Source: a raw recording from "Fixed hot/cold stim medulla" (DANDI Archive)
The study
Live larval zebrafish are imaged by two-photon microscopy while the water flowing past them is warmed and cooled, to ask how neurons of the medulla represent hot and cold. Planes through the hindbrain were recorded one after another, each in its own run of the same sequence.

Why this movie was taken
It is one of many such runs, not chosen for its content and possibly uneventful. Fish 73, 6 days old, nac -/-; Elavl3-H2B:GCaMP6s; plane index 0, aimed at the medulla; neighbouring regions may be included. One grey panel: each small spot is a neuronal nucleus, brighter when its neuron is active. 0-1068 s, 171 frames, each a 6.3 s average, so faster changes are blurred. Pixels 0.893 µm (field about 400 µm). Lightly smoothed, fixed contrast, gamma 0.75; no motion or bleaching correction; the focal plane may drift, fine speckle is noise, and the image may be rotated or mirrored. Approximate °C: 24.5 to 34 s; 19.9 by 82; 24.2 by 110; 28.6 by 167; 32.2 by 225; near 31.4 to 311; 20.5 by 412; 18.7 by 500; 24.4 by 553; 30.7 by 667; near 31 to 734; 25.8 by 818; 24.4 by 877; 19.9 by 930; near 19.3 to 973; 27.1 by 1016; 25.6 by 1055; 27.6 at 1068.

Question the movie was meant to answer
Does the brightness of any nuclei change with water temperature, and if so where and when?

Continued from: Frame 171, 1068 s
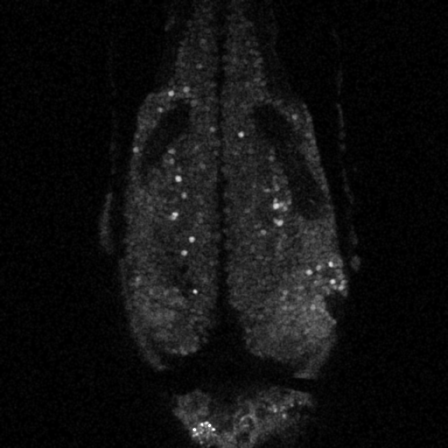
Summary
The larval hindbrain combined sustained, temperature-linked firing with brief activity shared across much of the medulla; H2B:GCaMP6s reported both with seconds of lag. Cold dominated. Of about 350 bright spots sampled, each roughly one nucleus, about 55 favored cold in all three coolings, against almost none when the stimulus was shifted in time. Paramedian neurons near the broad end, here called the cold core, mostly switched on near 20-21.5 °C (75-82, 408-440 and 905-942 s) and faded on rewarming (by about 107, 528 and 993 s). Counterparts across the midline joined them but mostly faded earlier. The core probably receives sustained cold drive, perhaps prolonged by recurrent excitation.

The largest cold population is lateral, at the broad end on the tight cluster's side. It rose gradually, from about 25 °C in the second cooling, was strongest near 20 °C, partly declined in the cold and faded on each rewarming. A narrow-end subset fired in the second and third cold periods and after bursts in cool water, but barely in hot bursts.

Shared bursts recruited the margins, columns and narrow end at many temperatures (for example 31, 145, 163, 251, 540, 653, 741 and 999 s), including one in steady water near 24.8 °C (616 s). Most coincided with a lengthwise jolt or smear, so they probably reflect movement that temperature may promote but does not time. Tight-cluster members rose after many bursts and often decayed over tens of seconds, so they look burst-linked.

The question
Yes for cold. The cold core opposite the tight cluster gives the sharpest answer: it is quiet at 0 and 842 s, bright in cold water at 427-515 and 911-980 s, and dim by 528 and 993 s. It joined hot bursts only briefly, so it is cold-preferring, not cold-exclusive. The same cells fire in hot water, so drift did not simply bring them into the plane. Of 72 spots in the lateral region on the tight cluster's side, 39 fired in at least two coolings.

For heat the evidence is weaker. Seven of those 72 fired in both hot periods, only two of them also among the cold responders, so heat and cold cells are mostly separate neighbours. One or two neurons in each lateral margin also stayed raised in both hot holds. These also join bursts, and the number of heat-preferring spots did not exceed chance in time-shifted controls, so no pure heat reporter is established.

Cooling rate and adaptation remain entangled in the lateral cold group. The tissue slid by about 6 µm across the fish, following temperature by roughly 50 s, so the focal plane probably shifted somewhat too. Tail movement was not recorded, and this is one plane of one fish.

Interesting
1. The cold core outlasts its counterparts: activity became one-sided at 94, 477-515 and 986 s. In other work, hindbrain populations hold one side active for about 10 s in alternation (PMC5608914), so lateralized persistence is plausible, as is a tilted plane. In two deeper planes of this fish the lateral cold population is on both sides, so its one-sidedness here is probably tilt. Moderate confidence in the pattern, low in its cause. Test with volumetric imaging of many fish, tail and eye tracking, and one-sided ablation.

2. One neuron beside the core, toward the narrow end, brightened at all three core shut-offs (107, 521-528 and 993-999 s), and again at 1061-1068 s on rewarming without prior core activity. It also flickered weakly in hot water. It could signal warming onset or be released from inhibition by the core; the last event favors warming. Moderate confidence. Test with repeated warming steps from several temperatures, then core silencing.

3. Lateral neurons often brightened just after bursts (547-553, 867 and 1011 s), sometimes on alternating sides. This suggests suppression during movement followed by rebound, though motion blur or refocusing could mimic it. Low to moderate confidence. Test at constant temperature with tail recording and a red structural marker, comparing real with fictive swimming.

